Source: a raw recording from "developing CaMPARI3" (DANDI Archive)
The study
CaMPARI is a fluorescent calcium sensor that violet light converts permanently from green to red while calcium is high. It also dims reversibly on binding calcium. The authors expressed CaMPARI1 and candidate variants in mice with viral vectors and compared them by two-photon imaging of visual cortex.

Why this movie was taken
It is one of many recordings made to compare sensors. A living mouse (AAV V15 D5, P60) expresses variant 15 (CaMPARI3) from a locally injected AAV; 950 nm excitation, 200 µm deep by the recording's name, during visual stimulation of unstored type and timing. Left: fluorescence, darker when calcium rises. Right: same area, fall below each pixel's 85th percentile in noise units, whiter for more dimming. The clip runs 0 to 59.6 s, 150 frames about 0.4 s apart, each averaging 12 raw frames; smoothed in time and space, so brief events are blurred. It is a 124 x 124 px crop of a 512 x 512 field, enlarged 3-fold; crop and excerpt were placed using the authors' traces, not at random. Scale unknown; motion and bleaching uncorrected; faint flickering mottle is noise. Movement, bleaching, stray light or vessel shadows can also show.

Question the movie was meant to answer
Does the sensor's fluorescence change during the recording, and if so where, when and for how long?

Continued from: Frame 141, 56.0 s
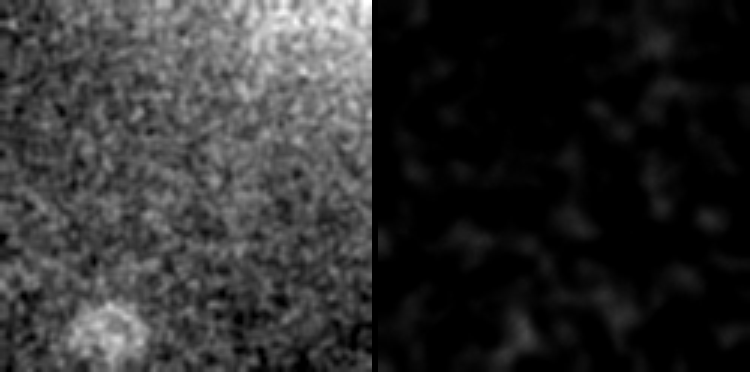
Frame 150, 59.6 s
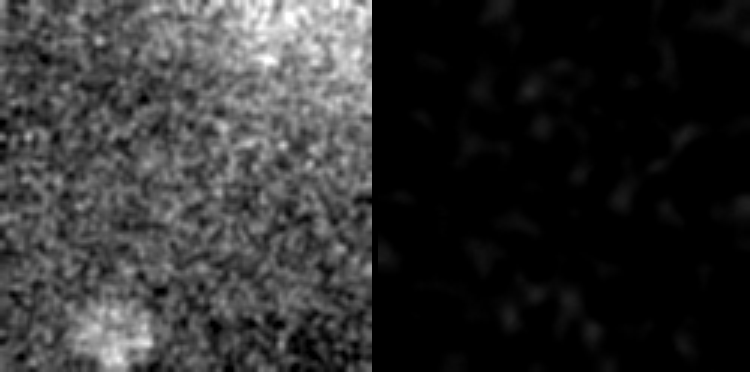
The axons, dendrites and labelled neuron return to their low-calcium state between cycles, with CaMPARI3 back near full brightness at 57 s. The last neuropil dimming, and the patch on the soma's edge, clear by 56.8 s, and the soma regains the brightness it had before its strong response. A brief shared dip follows: from 57.2 to 58.4 s the neuropil, glow and soma all lose about 2 to 3%, a little under half of a full spell in the neuropil, and most of it is regained by 59.6 s. It comes too early for a sixth onset, due near 62 s. A small calcium fluctuation across many processes could cause it, and so could vessels overshooting and settling after the spell, or movement.

The soma's ring and filled centre alternate between 56.8 and 59.6 s, as they do with noise throughout, so neither tells us about its calcium.

Over the clip, the whole field dimmed about every 12 s for four to six seconds, while this neuron responded convincingly only in the fourth cycle. Its extra dimming in the third and fifth was small and similar, and in the first two absent. Such variability is common in visual cortex, but without stimulus timing the shared dimming could still be blood absorption or movement.

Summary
In mouse visual cortex, a firing neuron admits calcium through voltage-gated channels; CaMPARI3 binds it and dims, then recovers as pumps and exchangers clear the calcium. Here the whole field, mostly a mix of unresolved axons and dendrites, dimmed together five times, beginning near 2.2, 14.2, 26.2, 38 and 50 s. Each spell lasted four to six seconds, took about 3 to 7% of the neuropil's recorded intensity and reversed, as repeated visual drive would produce. Brighter tissue lost more, which speaks against display light alone, but blood vessels widening with the activity, or evoked movement, would keep the same time.

One labelled soma mostly shared this loss. In the first two cycles it added nothing clear of its own, and in the third only a small, one-sided extra. In the fourth, dimming spread from its edge across the cell body by 40.8 s and reached nearly 19% at 41.2 to 41.6 s, then cleared by about 46 s to a level some 4% below its earlier one. A small extra dimming ran from about 51.6 to 55.6 s. Repeated spikes loading cytoplasm around a sensor-poor nucleus best explain the fourth episode; the third and fifth are suggestive only. By 57 s soma and neuropil were back near their bright, low-calcium state, and a brief shared dip followed at 58.4 s.

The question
The movie answers this partly. CaMPARI3 fluorescence clearly changes and recovers. The strongest change is in the soma, roughly 38.5 to 46 s: the map at 39.6 s shows the rise, 40.8 s the filled cell body and 44.4 s the residual ring. The neighbouring glow, which is brighter, lost about 9% against the soma's 18 to 19%, so shared light loss explains less than half of the soma's fall. The whole field dims about every 12 s, as at 16.0 s, and is nearly undimmed at 0.0 and 57.2 s. What remains unsettled is the cause: without stimulus times, a calcium-insensitive marker or motion correction, the shared dimming may not be calcium, and focus change at the soma is not excluded. Permanent conversion is not shown.

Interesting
1. The neuron responded strongly in one cycle and weakly or not at all in the others. It may prefer one stimulus among several, or its responses may vary with arousal. That the fourth cycle stands out is sure, its cause unknown; the small extra dimming in the third and fifth is only about twice the local variation. Aligning many repeats with stimulus identity, running speed and pupil size would separate these.

2. The shared dimming keeps a 12 s cycle, and another recording from this mouse dims at the same point of that cycle counted from its start, so it is probably locked to the stimulus sequence. Its cause is less sure. In mice expressing calcium-insensitive GFP, gratings also darkened visual cortex, and the authors attributed this to blood absorption while finding no stimulus-driven brain movement (PMC12119086). Repeating this recording with such a fluorophore beside CaMPARI3 would show how much is calcium.

3. In the fourth cycle the soma's own dimming was half developed about a second after the shared dimming, yet both passed the midpoint of recovery together. Input may need to accumulate before spikes load the soma. I am moderately sure of the late start. Unaveraged imaging with simultaneous cell-attached recording would test it.

4. A narrow patch in the upper-right glow kept dimming after the neuropil began to recover in the second and fifth cycles, and is visible at 54.4 s. It might be a process with prolonged calcium, or a shifting bright edge. I have low confidence. Motion-corrected imaging at higher magnification would help.

